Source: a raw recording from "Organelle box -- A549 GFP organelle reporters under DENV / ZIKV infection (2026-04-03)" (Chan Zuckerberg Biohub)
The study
Live A549 human lung adenocarcinoma cells, each well carrying one GFP-tagged organelle marker, were imaged every 6 h on a spinning-disk confocal in two uninfected wells, a Dengue-virus well and a Zika-virus well.

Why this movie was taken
It is one uninfected control field (well A2) of 34 fields filmed with this marker: 16 uninfected (A2, B2), 9 Dengue (C2) and 9 Zika (D2). The collection allows comparison of organelles with and without virus; this field was not chosen for what it shows. Left panel: GFP-tagged NCLN, an endoplasmic reticulum marker, as a maximum projection that may not span the whole cell depth, with gamma 0.7, fixed contrast and possible saturation. Right panel: label-free phase of the same field, one plane. No channel reports infection; virtual-stain nucleus and membrane channels are not shown. Scale 0.352 µm per pixel. Only 4 frames, at 0, 6, 12 and 18 h after the first, so cells can move, divide or detach unseen between them. Bleaching, drift and focus are uncorrected; fields of one well may overlap.

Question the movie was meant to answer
How do the ER marker's distribution and brightness, and the cells' shape, number and position, compare across 18 h without virus, and what, if anything, changes?

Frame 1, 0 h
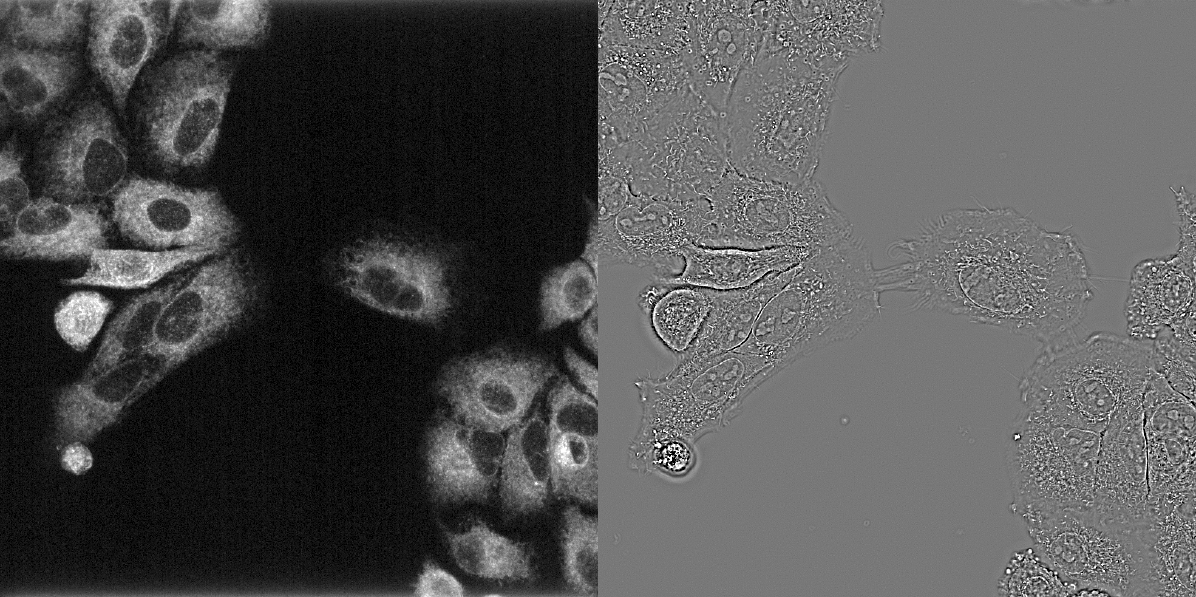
These A549 cells carry GFP on NCLN (nicalin), an ER membrane protein that works with NOMO and TMEM147 at the translocon, where ribosomes insert multi-span proteins into the membrane [PMC7505659]. The ER is one continuous membrane from the nuclear envelope to the peripheral network, which microtubules and motors spread through the cell. Dengue and Zika are known to build their replication sites on ER membrane, so this uninfected well shows how much the ER and the cells vary over 18 h without virus.

At the start, the cells form two epithelial islands flanking bare substrate, with one well-spread cell between them. NCLN marks a fine, nearly continuous cytoplasmic ER, densest around the nucleus, and rims many nuclei, as expected where the ER joins the outer nuclear membrane. The signal fades toward flat edges: phase shows the lone cell's lamella reaching well beyond its detectable ER and apparently already touching the right island at one corner. Thin strands toward the left island may be retraction fibres or protrusions. An NCLN line crosses the lone cell's nucleus within a single phase outline, probably an envelope fold.

Brightness differs between neighbours, probably through both expression and thickness: compact and rounded cells stack more ER in the projection. The larger rounded cell shows no clear nuclear void and could be mitotic or weakly attached; the small, granular, refractile one is probably dying.

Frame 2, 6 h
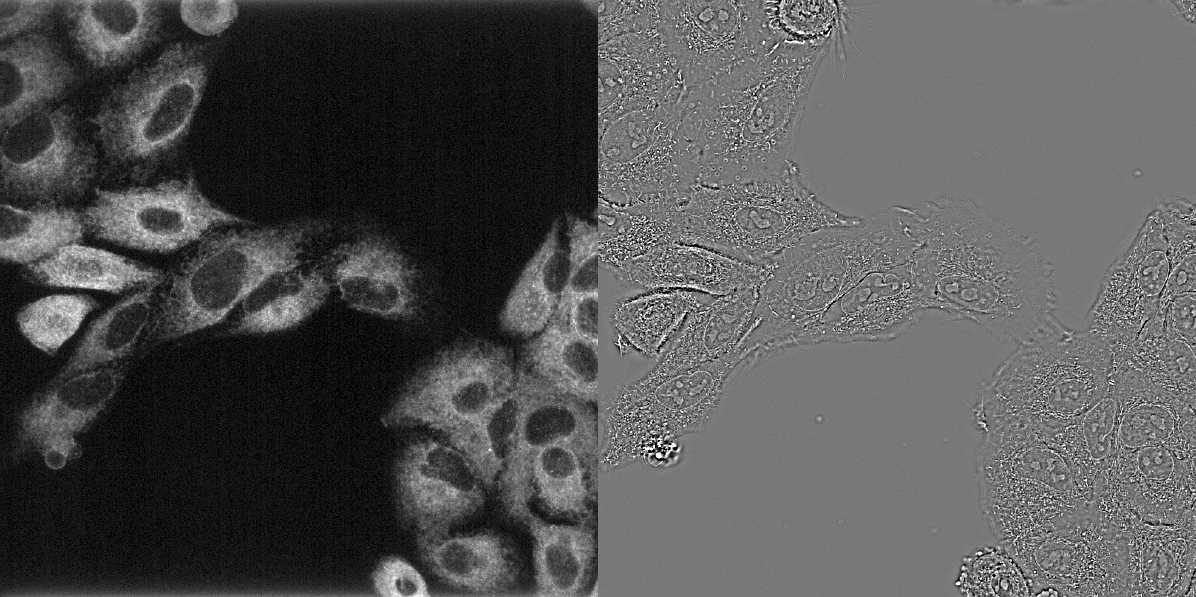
Over these 6 h the left island has grown out to the gap cell and the two now form a chain, while the ER keeps its perinuclear density, nuclear rims and broadly similar brightness. The whole field also slid sideways by about 9 µm, so only displacement relative to the substrate or neighbours counts as migration. With that removed, an edge cell with a large oval nucleus has advanced about 25 µm, consistent with lamellipodial crawling, whereas the leading nucleus lies almost where the lone cell's nucleus was; the left side did most of the closing. Phase shows close apposition where only thin strands spanned before, and the leading lamella still meets the right island across a narrow contact, extending beyond its detectable ER.

Two nucleated cells now lie beyond that edge cell, where there was one. Both nuclei look about a third smaller than the lone cell's, which favours an unseen division; but the leader's notched nucleus recalls the earlier creased one, so a neighbour may instead have moved in.

The larger rounded cell has become angular and more spread, with still only a hint of a nuclear void, so it was adherent rather than detaching; a prolonged mitosis is unlikely. Another cell at the upper edge is now round with retraction fibres, possibly entering mitosis. The granular cell's NCLN has shrunk to small, dim, vesicle-like remnants, supporting death.

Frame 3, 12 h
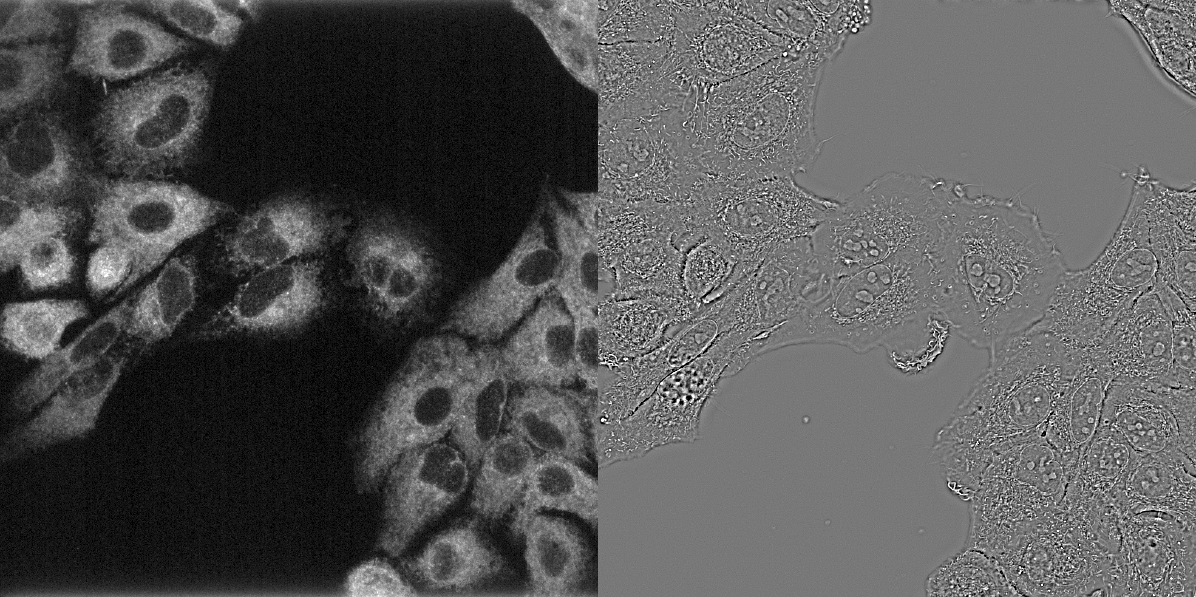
The bridge to the right island has broadened from a narrow contact to a wide front, about 24 to 48 µm at its narrowest crossing, because both sides moved. The leading nucleus has advanced about 12 µm toward the right island, whose upper edge cell has extended a broad front to meet it, carrying NCLN-marked ER close behind. The leader's lamella itself remains largely ER-poor, so contact seems to be made by actin-driven membrane ahead of the ER; junctions cannot be confirmed. Two cells behind the leader hold most of their ER on the side facing the right island, an early sign of front-rear polarity.

Near the earlier large oval nucleus there are now two smaller nuclei, and the chain region gains a nucleus overall. An unseen division is likely, though a neighbour could have crawled in. An NCLN line again divides the leader's nucleus, as in the lone cell at the start, more likely a deep envelope fold than binucleation. Another right-island nucleus also has NCLN indentations, so such shapes occur without virus.

In the left island, a very bright round cell with no clear nuclear void and a compact neighbour have replaced a bright elongated cell, through division, rounding or rearrangement. At the upper edge, a flattened interphase cell replaces the rounded one, consistent with respreading. Round refractile bodies now fill a lower-arm cell, and the dying cell's remnants are no longer seen. The granular crescent on the chain's margin lacks detectable NCLN, so it is probably a ruffle or debris. Elsewhere, ER distribution is broadly unchanged.

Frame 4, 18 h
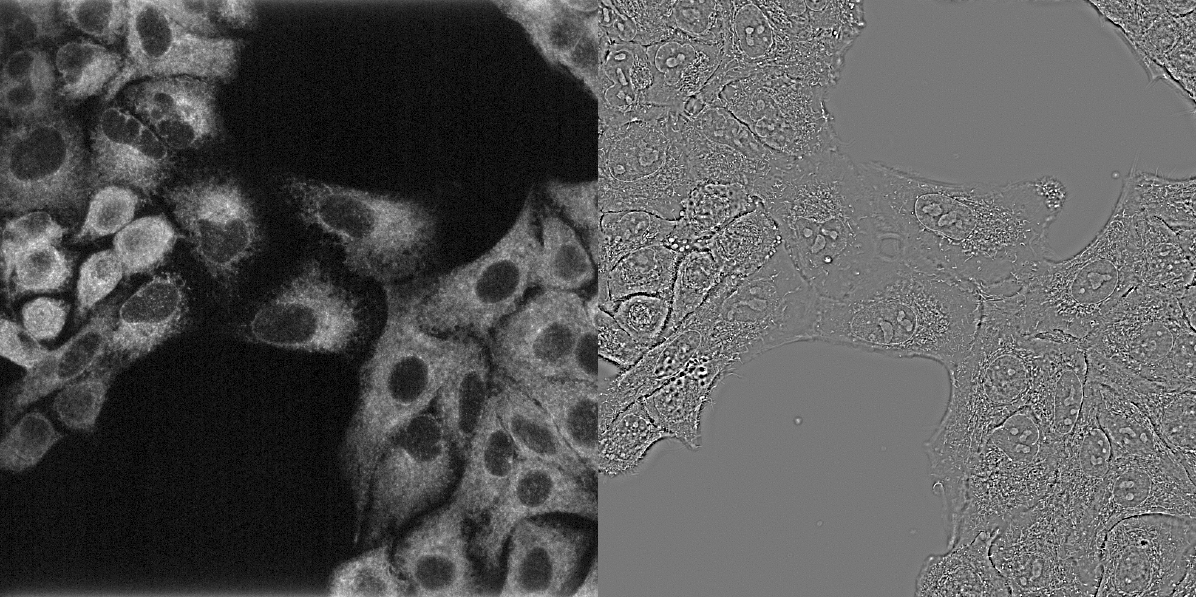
The bridge has matured into a broader sheet, now about 60 µm at its narrowest: its cells have spread apart, and phase shows their thin margins meeting each other and the right island. The two bridge cells nearest that island now hold their dense NCLN-marked ER even further toward it, with nuclei toward the opposite side. Front-rear polarity, already visible in bridge cells at 12 h, has thus strengthened at the contact, although the thinnest margins still lack detectable ER. If the upper bridge cell is the former leader, its now single, oval nucleus favours a fold over binucleation. The granular crescent is gone, but a similar NCLN-free clump sits on the upper bridge cell's front margin, consistent with transient ruffles, though debris is possible.

In the left island, two cells with lobed nuclei face each other across an ER-poor seam, centred where a bean-shaped nucleus lay. They are probably daughters; one has smaller separate nuclear voids, which could reflect recent envelope reassembly or abnormal segregation. Nearby, compact cells of much the same NCLN brightness occupy the place of a well-spread cell, more like an unseen division or contraction than a rise in ER marker. One of them contains round refractile bodies, as the lower-arm cells do.

Across 18 h, uninfected cells migrate, change shape and probably divide while perinuclear ER organisation persists; lobed nuclei and compact cells therefore need no virus.

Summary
The ER forms one membrane network joined to the nuclear envelope and spread outward, as known from other cells, by microtubules and motors. NCLN marks it here, dense around nuclei and thinning toward flat margins. At 0 h, two A549 islands flank a bare gap holding one spread cell, whose thin lamella already appears to touch the right island at a corner while only strands link it to the left. By 6 h, a left-island edge cell has advanced about 25 µm and the cells form a chain. By 12 h, the narrow contact with the right island has widened as the leader advances and that island's upper edge cell extends toward it. By 18 h, the bridge is a broader sheet of spread cells with thin contacting margins, its narrowest crossing having grown from about 24 µm at 6 h to about 60 µm. ER-poor lamellae lead, probably driven by actin, while the dense ER stays near the nuclei. Cell number in the bridge rises by 12 h, probably through unseen divisions. One granular cell has shrunk to remnants by 6 h and probably died. Left-island cells become compact by 18 h without becoming clearly brighter, and perinuclear ER organisation persists in most cells throughout.

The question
The movie answers this partly. All four frames show that NCLN keeps its reticular, perinuclear pattern with nuclear rims. Typical ER brightness stays flat, while the brightest cell areas dim modestly (the top 5% of cell signal by roughly 14%), as they also do in two other uninfected fields; bleaching, spreading or focus could explain this, and cell-to-cell differences are larger. Saturation is negligible. Shape and position change clearly: the left side of the gap closes by 6 h, and the bridge broadens through 12 and 18 h. Nuclei appear more numerous, locally at 6 and 12 h and in the left island at 18 h, but field drift and cells crossing the borders prevent a firm count. One control field sets a baseline; it cannot show what virus changes.

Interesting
1. ER lags behind advancing lamellae (0 to 18 h), and from 12 h two bridge cells hold denser ER toward the right island, more strongly at 18 h. Spreading may outpace ER extension along microtubules, with ER following polarity; in wound-edge cells the nucleus is known to move away from the leading edge while ER gathers around it [PMC9120458]. The lag is fairly certain, though very thin ER could be undetected; the cause is a guess. Minute-scale imaging with actin and microtubule markers, plus nocodazole, would test it.

2. Two adjacent left-island cells have lobed nuclei at 18 h, one with smaller separate nuclear voids. They may be daughters with incompletely remodelled envelopes or missegregated chromosomes. Confidence is moderate for the shape, low for the cause. Frequent imaging with H2B and lamin markers would separate these.

3. Round, refractile bodies fill a cell in the left island's lower arm at 12 h and persist there at 18 h, roughly 30 µm from where the dying cell's remnants sat at 6 h; similar bodies fill a compact left-island cell at 18 h, so engulfed remnants are unlikely to explain all of them. They could be lipid droplets, vacuoles or engulfed remnants. Their presence is fairly certain, their identity is not. Lipid dye, LAMP1 and labelled apoptotic cells would distinguish them.

